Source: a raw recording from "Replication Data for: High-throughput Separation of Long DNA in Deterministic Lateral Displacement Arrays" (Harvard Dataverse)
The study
The authors push stained, purified DNA of several lengths through micropillar arrays and measure where across the channel it leaves. In DLD, small particles should follow the flow while larger ones are bumped sideways by the pillars. There are no cells; transport is passive.

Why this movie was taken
It is one of many recordings varying DNA length, concentration and driving pressure, made to compare lateral distributions at the inlet and outlet. Here, phage lambda DNA (48.5 kbp) at 117 µg/mL, the higher of two concentrations (semidilute), is driven at 50 mbar, about 480 µm/s in the gaps. Buffer: 5x TE, 3% beta-mercaptoethanol, Pluronic. The sample enters along one side beside DNA-free buffer. Grey is widefield fluorescence of YOYO-stained DNA; pillars (pitch about 18 µm, gaps 2.8 µm) are unstained. View: outlet region, 10x, 1.6 µm/pixel; flow inferred bottom to top. 220 raw frames, 101.7 ms apart (exposure 100 ms), 18.82 to 41.10 s of a 60 s recording; flow start unknown. DNA crosses more than half a pillar pitch per frame, so motion is blurred and apparent pattern motion may be aliased. Light Gaussian smoothing, fixed contrast, gamma 0.7; brightness is not comparable between movies.

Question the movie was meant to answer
How is the concentrated lambda DNA distributed across the array outlet at this pressure?

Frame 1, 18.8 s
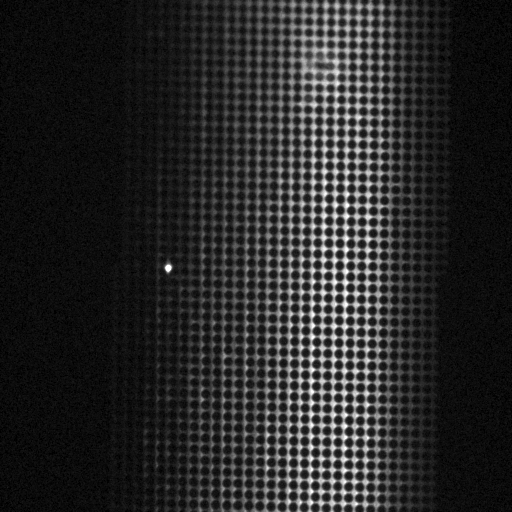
Here, long DNA molecules pass through a pillar array that can sort them by size and deformability. In dilute solution, a relaxed lambda coil is roughly a micrometre across, and a small coil should zigzag with the fluid while a sufficiently large one is bumped sideways at successive pillars. DNA is a soft object, however: shear in the 2.8 µm gaps is probably fast compared with coil relaxation, so molecules should stretch and recoil repeatedly, changing their effective size. At 117 µg/mL neighbouring coils also overlap, so entanglement and elastic stress may alter their paths. The experiment asks where these crowded molecules end up across the outlet.

DNA already fills the interstices throughout the viewed length, so this is an established stream, not an arriving front. YOYO fluorescence shows the greatest DNA load off-centre, in a broad band that falls steeply toward the nearer wall and tails gradually across the array toward the other. This spread could reflect mixed bumping and zigzagging, dispersion or a wide inlet stream; without the inlet profile, displacement cannot be assigned. The exposure blurs individual molecules. The isolated intense spot may be an aggregate caught on a pillar, and the hazy patch downstream remains unexplained; later frames must show whether either moves.

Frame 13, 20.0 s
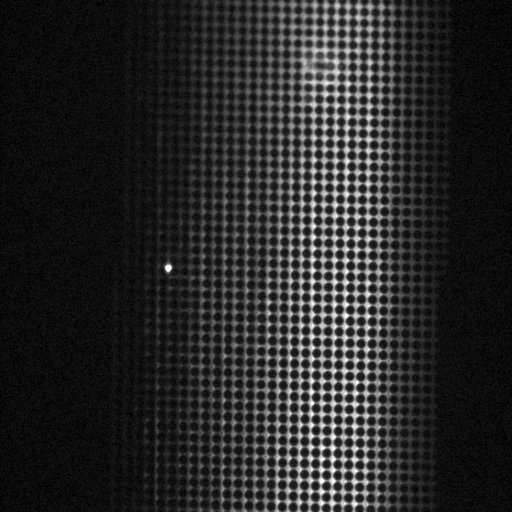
The DNA stream is holding a steady lateral distribution while its contents move on. The dense band, its steep side toward the nearer wall and its long sparse tail stay in place, yet slightly richer and poorer stretches of DNA travel downstream inside individual lanes at about 190 µm/s. That is some 220 µm in this interval, about a quarter of the view, so the pattern is being continually resupplied. This drift is what makes the gaps flicker, and it supports the inferred flow direction. In the fifth lane from the sparse-side wall, DNA load rises by roughly 15%, a small change against the whole band. Shear in the gaps probably still stretches the coils, but no band-wide wave or sustained sideways shift is resolved.

The intense spot does not move despite the flow, which supports an aggregate lodged at a pillar. The hazy patch also stays put, so it is not a passing clump of DNA; a local array defect or material stuck to the device are possible explanations. Neither visibly redirects the wider stream.

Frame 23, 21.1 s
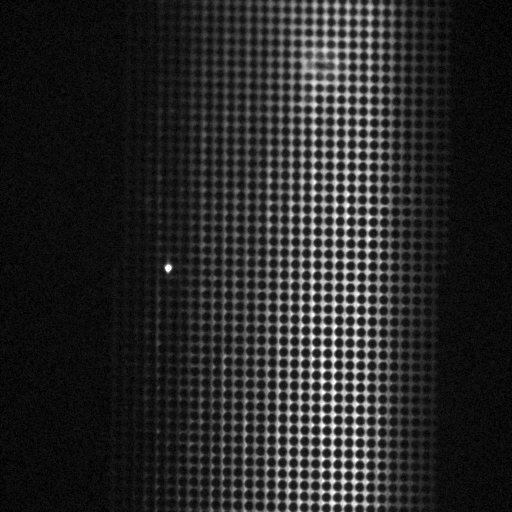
The DNA stream keeps its profile for another second while its contents move on. Fresh molecules replace those that leave, and the dense band keeps its place between a steep flank and a long tail. Brightness changes in single gaps are passing stretches of richer or poorer DNA: each moves down its own lane and does not spread sideways, so no developing blockage or band-wide elastic wave is visible.

Both channel walls step sideways by about one pillar column partway along the view, whereas the columns run on nearly straight. Fluid following the walls should therefore shift about one lane every fifty pillars, while fully bumped DNA should stay between the same columns. DNA-rich stretches travel about a dozen pillars in this interval and keep their lanes. This leans toward bumping, but weakly, because the fluid itself would have crossed only a quarter of a lane. A bumped minority or dispersion could still feed the tail.

The bright spot stays lodged and the hazy patch persists, with no growing accumulation at either site.

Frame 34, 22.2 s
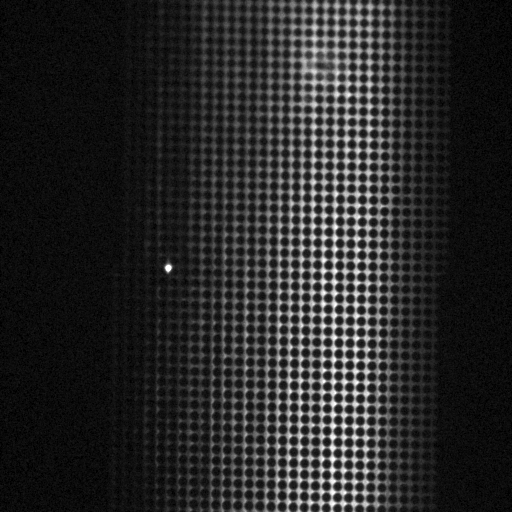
The DNA stream remains close to steady state, its dense band and steep flank unchanged. Incoming and outgoing DNA balance on this timescale, and crowding has not visibly led to clogging or a wave that crosses the band. Small concentration differences do travel, however: richer and poorer parcels ride downstream within single lanes at roughly 170–200 µm/s. In the fourth and fifth lanes from the sparse-side wall such parcels are unusually rich, so the tail's outer edge is well filled now.

In the sparse tail, YOYO fluorescence is stronger in the lanes running along the flow than in the spaces between successive pillars of a column. Most molecules there are probably carried through the streamwise gaps, with few entering the slow fluid behind each pillar. Such lanes are expected for both zigzagging and bumped molecules, so they do not identify the transport mode.

The presumed aggregate neither grows nor sheds a visible trail. The hazy patch is also unchanged.

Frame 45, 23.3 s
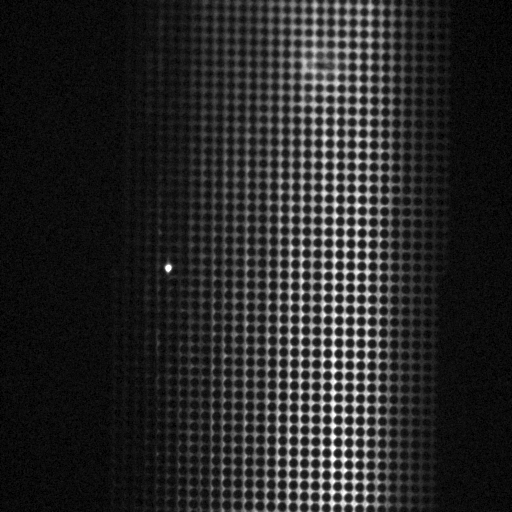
The DNA stream stays near steady state. Its dense band and steep flank keep their places, while the rich parcels near the tail's outer edge begin to pass: DNA load in the fifth lane from the sparse-side wall falls by about 15%, starting at its upstream end.

The stable profile helps narrow down where the tail comes from. In dilute solution a lambda coil diffuses at roughly half a square micrometre per second, and crowding should slow it. DNA takes four to five seconds to cross the view, during which a molecule would wander only a few micrometres, less than one pillar spacing. Thermal diffusion here therefore cannot spread DNA over so many columns. The tail was probably built upstream, by a broad inlet stream, partial bumping or flow-driven mixing.

One faint YOYO-stained object in the third lane from that wall has now passed nearly 40 pillars without leaving its lane. A molecule following the average flow would probably have changed lane by then, so this one looks bumped. The lodged spot and hazy patch are unchanged.

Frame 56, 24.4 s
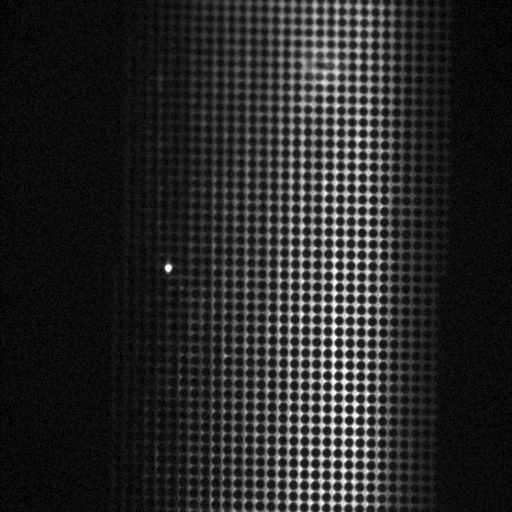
The DNA stream is still near steady state: the dense band and both flanks keep their places, and the lodged spot and hazy patch are unchanged.

This profile suggests that crowding differs across the stream. Estimates of lambda's overlap concentration run from a few tens of µg/mL to about 100 µg/mL; one group working in the same buffer puts 400 µg/mL at about four times overlap [PMC10893274]. The sample is therefore at or somewhat above overlap, and only the dense band is likely to be semidilute. Toward the far edge, YOYO fluorescence falls to a small fraction of the peak, so coils there may travel nearly alone. DNA in the densest lanes moves at about 165 µm/s, against about 195 µm/s in the inner tail, as a more viscous, crowded solution might.

Individual objects differ more. In the third lane from the sparse-side wall, a faint one has slowed to roughly 30 µm/s while others pass through the same lane. It may be hugging a pillar, floor or ceiling, or be briefly entangled; the frames do not tell which.

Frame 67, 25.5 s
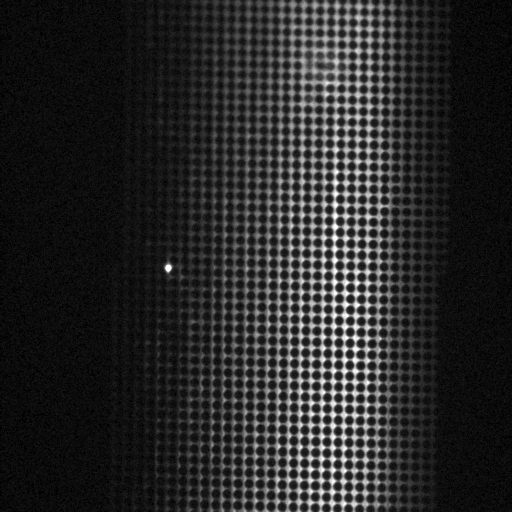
The DNA stream as a whole remains near steady state, with no sustained sideways shift, blockage or new accumulation. Its dense core is not uniform, though: runs of several successive spaces are richer or poorer by about 5–10%, and these runs move downstream along their lanes at roughly 165–200 µm/s.

Independent molecules would largely average out in such well-filled spaces. The runs therefore probably mean that DNA reaches the view in slightly richer and poorer parcels, perhaps because entangled coils travel together or the sample was imperfectly mixed. Neighbouring lanes vary almost independently, so this is not a wave spanning the band. In related arrays, concentrated DNA forms device-wide waves [PMC10893274], but at 400 µg/mL and only above a Deborah number of about 100 [PMC10603618]; slower, more dilute DNA should be more stable.

The slow object in the third lane from the sparse-side wall regains speed toward the end. The lodged spot and hazy patch are unchanged.

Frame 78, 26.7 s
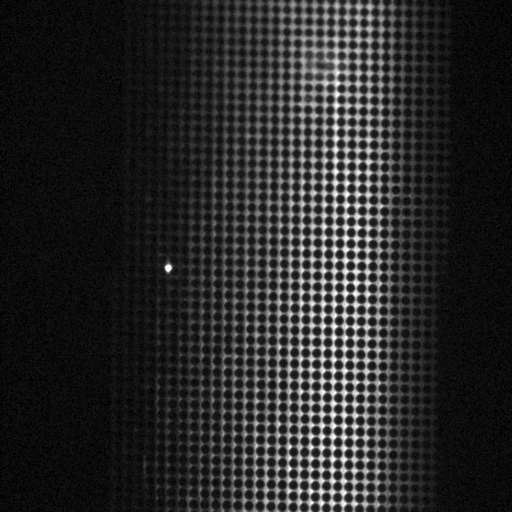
The DNA stream is still in steady state overall, and its sparse edge now gives a clear glimpse of transport. A YOYO-stained streak, brighter than its surroundings, enters the fourth lane from the sparse-side wall, well upstream of the lodged spot, and moves about 280 µm/s. At that speed the exposure alone would smear it over some 28 µm. Its length of roughly 45 µm leaves a further 15–20 µm that could be a single lambda molecule near its full stretched length of about 20 µm, or a small clump. It shows no lane change, but so short a path cannot separate zigzagging from bumping.

It outruns most DNA here, which moves at 165–205 µm/s. Larger objects are held nearer the fast middle of a lane, which could explain this.

In the dense core, rich runs keep passing down their lanes, but the same lane is repeatedly the brightest over much of its length, so some of the pattern is a standing difference between lanes set upstream. The lodged spot and hazy patch are unchanged.

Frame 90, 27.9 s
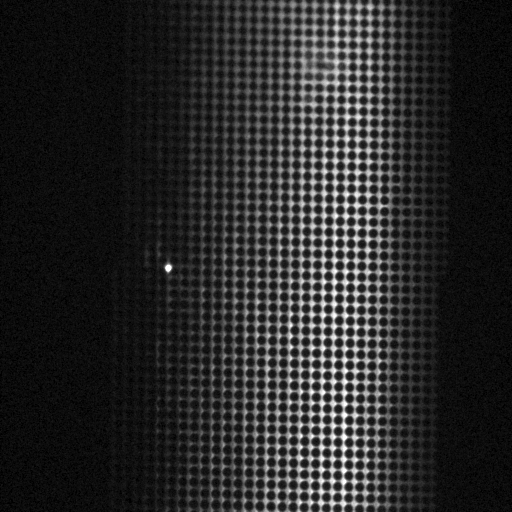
The DNA stream remains steady, and a single object now reveals how fast and in which direction material moves. The faint streak seen last time advances through successive frames to the level of the lodged spot, directly supporting the inferred flow direction. It covers about 335 µm in 1.2 s, or roughly 280 µm/s. This is below the stated gap speed because DNA slows in the wide spaces between gaps, yet well above the 165–205 µm/s of most DNA in the stream.

It keeps the same lane past nearly 20 pillars. Bumping would do this, but so would zigzagging between infrequent lane changes, so the mode stays open. As it draws level with the spot, a second streak lies beside it in the adjacent lane. That one was already travelling there, more slowly, and is being caught up by the first, so the pair is a second object in its own lane and not a lane change. The spot and hazy patch are unchanged.

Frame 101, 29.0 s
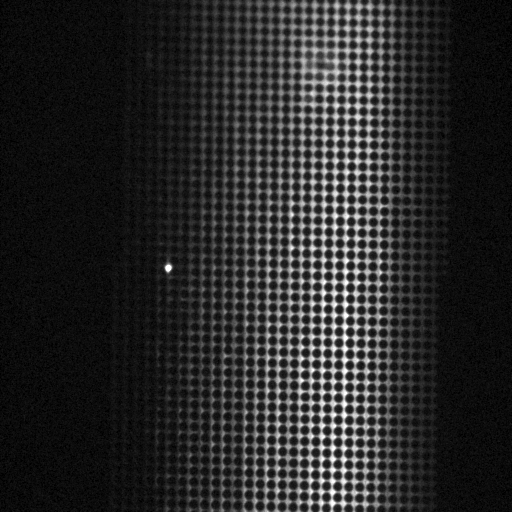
The DNA stream keeps its steady profile, while the bright object in the fourth lane from the sparse-side wall is carried on downstream. It covers roughly 315 µm in 1.1 s, about 285 µm/s, matching the previous estimate and giving no sign of snagging. Its neighbour in the adjacent lane moves at about 225 µm/s, falls behind and merges into fainter DNA. The two are therefore separate objects that happened to draw level.

The brighter one has now held one lane past about 40 pillars at nearly constant speed. DNA following the average flow should change lane once in about fifty pillars, and its speed should vary as it drifts across the lane, so this object is probably bumped. Being brighter than most, it may be a clump, and need not represent every molecule.

In the tail, a tiny speck stays at one gap, as it has since the first frame, so it is a fixed object and not a brief hook. The bright spot and hazy patch are unchanged.

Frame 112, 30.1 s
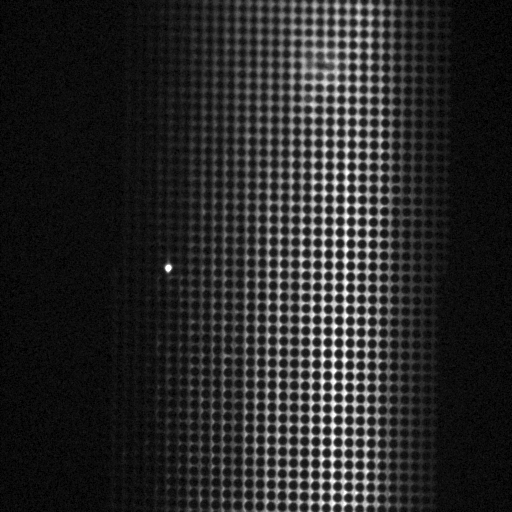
The DNA stream stays in steady state. In its core, the richest lane of the upstream half differs by one column from the richest lane farther downstream, in the direction the walls lean. This looks like molecules handing over between lanes, but it has a simpler source: the downstream neighbour still carries a rich parcel that entered upstream several seconds ago and is riding out along its own lane. It therefore gives no support to zigzag motion. Parcels elsewhere in the core likewise move down their lanes without stepping across.

At the sparse edge, the tracked bright object leaves the downstream end of the view about 0.3 s into this interval, so it is carried out rather than captured. It crossed the whole view, some 45 pillars, in one lane. Behind it, the fourth and fifth lanes from that wall carry about a tenth less DNA than a second ago.

The tiny bright point in the tail persists at its gap without growing, so lodged DNA or a pillar defect is likely. The larger spot and hazy patch are unchanged.

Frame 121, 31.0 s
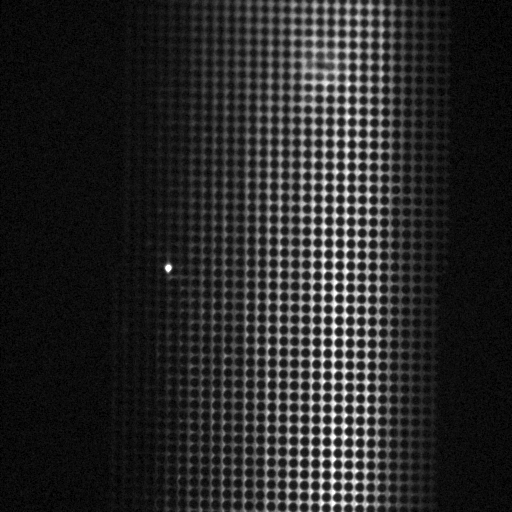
The DNA stream remains in steady state, and last time's mismatch between the richest lanes upstream and downstream is still present a second later. DNA in view is largely replaced only every four to five seconds, so one rich parcel still on its way out explains this persistence; it does not show molecules following the average flow into the next lane.

Both walls step toward the DNA-rich side by about one column near the lodged spot. Fluid must shift sideways on average to follow them, so DNA that keeps its lane is moving relative to the fluid, away from the nearer wall. That is what bumping means here.

In the tail, the tiny bright point stays at the same gap, now for twelve seconds. Flow at roughly 200 µm/s would probably pull a loosely hooked lambda molecule free within a fraction of a second, so adhered DNA, a small aggregate or a pillar defect is more likely. The fourth and fifth lanes from the sparse-side wall go on losing DNA. The larger spot and hazy patch are unchanged.

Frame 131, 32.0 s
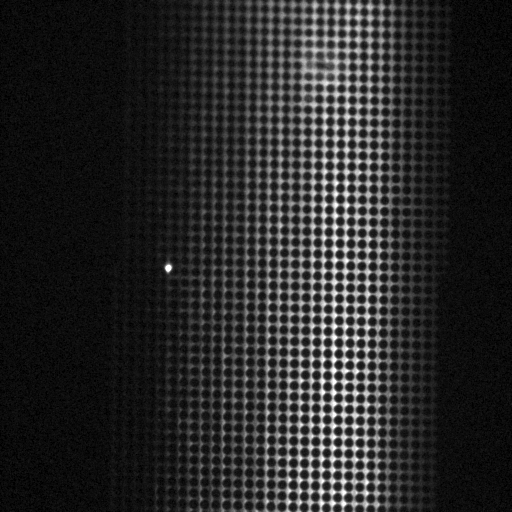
The DNA stream remains in steady state, its core and flanks holding place. The rich core parcel has now largely left the downstream end, and the same lane is richest, or nearly so, along the whole view. The earlier mismatch was therefore transient, a parcel in transit and not a standing lane change.

The measured speeds qualify the opening picture of stretch and recoil. Most DNA here moves at 165–205 µm/s and reaches the next pillar in roughly 90–105 ms; the brightest objects need about 60 ms. Lambda DNA in dilute, water-like buffer takes about 0.1 s to relax, and 1.4 s has been used for a 400 µg/mL solution in related arrays [PMC10603618]. Crowded coils therefore probably enter each gap still partly stretched. Stretching along the flow would make them narrower sideways and could weaken bumping, although individual shapes are not resolved.

The tiny point stays put in the tail, whose outer lanes remain depleted. The lodged spot keeps its size, but it is saturated, so gain or loss of DNA there could be hidden. The hazy patch is unchanged.

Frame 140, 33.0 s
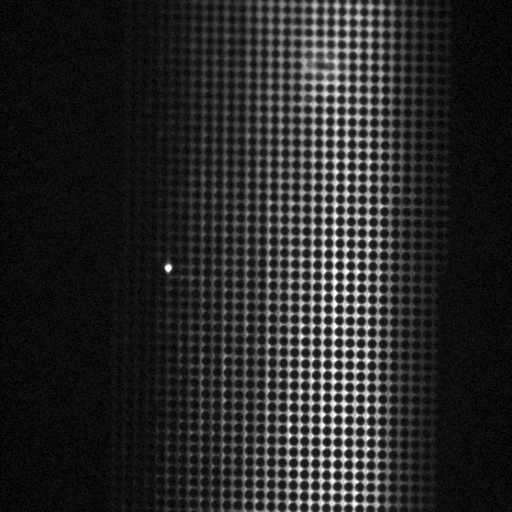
The DNA stream remains in steady state: incoming DNA still balances what leaves, and the dense core and steep flank stay where they were. Parcels in the core differ by their usual few per cent and pass down their lanes, so no collective wave is shown.

The tail is more uneven. Over much of it, stronger and weaker YOYO lanes roughly alternate, more clearly now than at several earlier times. A fixed sampling effect should not come and go like this. More likely, neighbouring lanes carry different loads because DNA entered them unequally upstream and then stayed in its lane. Zigzagging over many columns would tend to blur such differences, so their survival favours DNA that keeps its lane.

The fourth and fifth lanes from the sparse-side wall now carry only a little over half the DNA they held at about 21–22 s, so the tail's outer edge has thinned.

The tiny point in the tail dims and brightens in place without growing, perhaps as DNA passes a fixed object. The lodged spot and hazy patch are unchanged.

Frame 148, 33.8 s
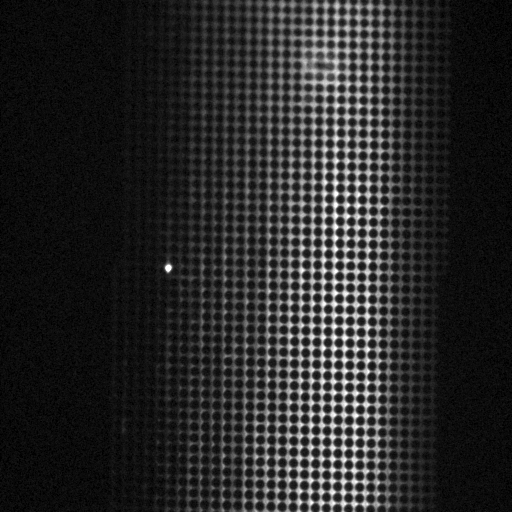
The DNA stream stays in steady state, while another isolated object shows how sparse the stream becomes at its far edge. A faint YOYO-stained streak, two or three pillar spacings long, travels downstream in the second lane from the sparse-side wall. It covers roughly 110 µm in about half a second, or around 210 µm/s. That is slower than the bright object tracked earlier but close to the speed of most DNA in the inner tail, so it needs no special explanation such as hooking.

A few molecules or small clumps therefore reach almost to the far wall, well beyond the dense band. The streak keeps its lane past about six pillars, far too few to tell bumping from zigzagging, and does not show whether it was displaced upstream or entered there.

In the core, rich runs pass within their usual range, and the tail's fourth and fifth lanes stay thin. The tiny point in the tail holds its gap, and the lodged spot and hazy patch are unchanged.

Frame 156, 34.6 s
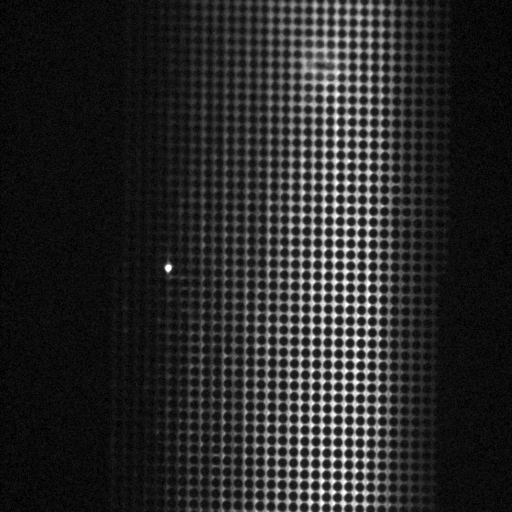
The DNA stream stays in steady state, and the isolated object in the second lane from the sparse-side wall is still being carried downstream. The YOYO-stained streak weakens in the same lane and covers roughly 170 µm in 0.8 s, again about 210 µm/s. This is slower than the bright object followed earlier, yet normal for DNA in the tail.

The difference between objects probably reflects where each one rides. Flow is fastest midway between pillars and midway between floor and ceiling, so a molecule nearer a pillar or a surface lags without being hooked, while a larger clump is kept nearer the fast middle. Wall drag is less likely, because pillars usually screen a side wall's influence within a lane or two. The fading could reflect recoil, a change of depth or the object slipping toward noise.

It has kept its lane past about 16 pillars, still too few to identify bumping. Core parcels pass as before, the tail's outer lanes are near their thinnest, and the lodged spot, tail point and hazy patch are unchanged.

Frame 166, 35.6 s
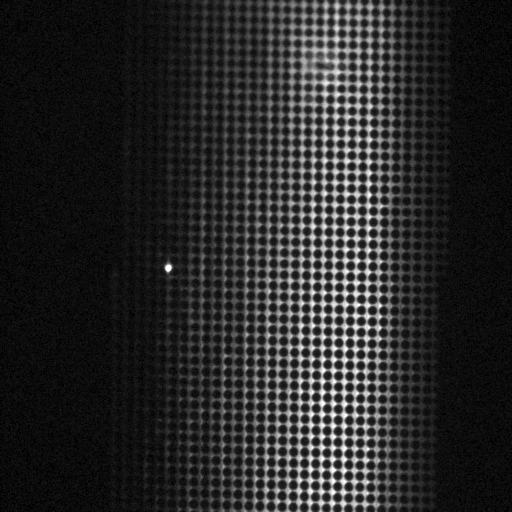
The DNA stream stays in steady state: its dense core and steep flank hold their places, with rich runs passing within their usual range. The tail's fourth and fifth lanes remain thin.

The object in the second lane from the sparse-side wall reaches the level of the lodged spot and passes the wall step without changing lane. Beyond the step its lane becomes the outermost one, and it speeds up from about 210 to nearly 400 µm/s. Flow is probably easier along the open channel wall there, the opposite of what wall drag alone would give.

A second very faint trace runs up the outermost lane upstream of the step at about 270 µm/s and is just reaching the step. Its lane ends there, so fluid and DNA must be turned inward, but that move is not yet resolved.

The tail point is still held at its gap. The lodged spot and hazy patch are unchanged.

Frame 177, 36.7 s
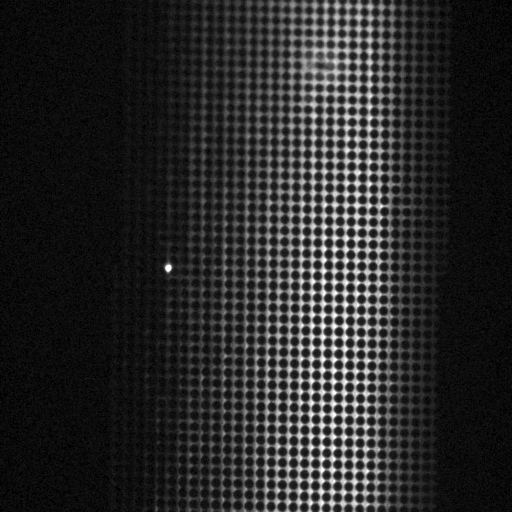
The DNA stream stays in steady state: the core, both flanks and the lodged spot hold. At the wall step, the trace in the outermost sparse lane disappears at about 35.7 s, and a faint one starts in the next lane inward just beyond the step and runs on at about 500 µm/s. This is the expected move: DNA whose lane ends at the wall is turned inward by one column. It is forced by the wall, so it says nothing about zigzagging elsewhere. The tail point holds its gap.

The persistent profile bears on the original question. DNA load peaks roughly a third of the channel width from the nearer wall, while the lanes against that wall carry much less. If the sample entered hugging that wall, pure flow-following should leave it richest there. In the same kind of array, dilute lambda DNA does leave against that wall at 2000 mbar and peaks progressively farther away at 1000, 500 and 100 mbar. The off-wall peak therefore probably records net sideways transport upstream, by bumping that weakens as faster flow deforms the molecules. A pressure-dependent inlet stream could still contribute.

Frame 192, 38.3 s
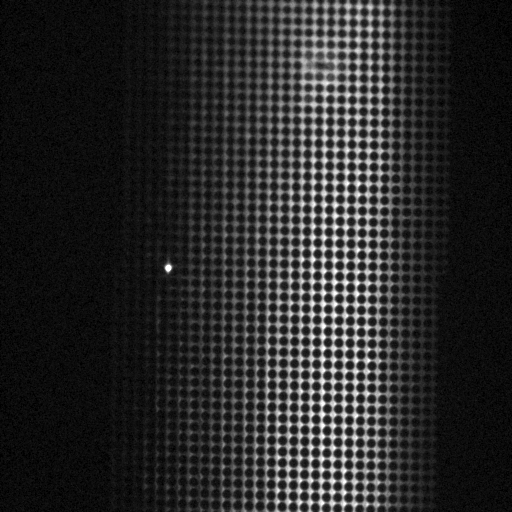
The DNA stream stays in steady state, with its off-wall peak and steep flank in place. At the 170–195 µm/s measured for most DNA, about a third of what was in view has been replaced in this interval, and roughly four view lengths since the movie began. The profile is therefore set by steady transport rather than by one batch of sample, and crowding has not caused progressive clogging here. One part does change: the fourth and fifth lanes from the sparse-side wall are refilling, first at their upstream end, so the earlier thinning was a lean stretch of supply travelling through.

The hazy patch is more informative than I allowed. YOYO fluorescence there partly veils the dark outlines of several pillars, while neighbouring pillars still exclude DNA clearly. A similar patch sits at the corresponding place in recordings of dilute DNA, so it is probably a fixed feature of the device, such as damaged pillars or material above or below them. No detour of the DNA around it is seen.

The lodged spot is unchanged.

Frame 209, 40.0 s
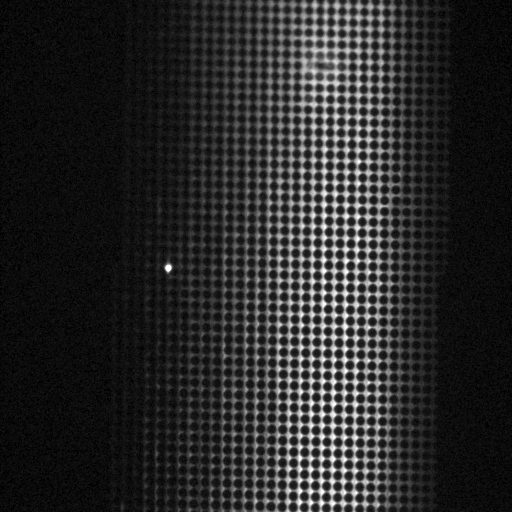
The DNA stream remains in steady state: supply still balances loss, and the off-wall peak and steep flank hold while about 40% of the DNA in view is replaced. Parcels in the core pass down their lanes without forming a band-wide wave or blockage. The fourth and fifth lanes from the sparse-side wall have refilled, so the tail's outer edge is again well supplied.

The array geometry adds something to the off-wall peak. Going downstream, both walls step toward the DNA-rich side. Molecules bumped along the straighter pillar columns therefore end up progressively farther from the nearer wall, which is the direction needed if the sample entered hugging it. With pure bumping from a narrow inlet I would expect a compact displaced band, so the broad tail fits molecules bumped for differing fractions of their journey upstream. A wide inlet stream could still contribute to this profile.

The tiny point is still held at its tail gap. The lodged spot and hazy patch are unchanged.

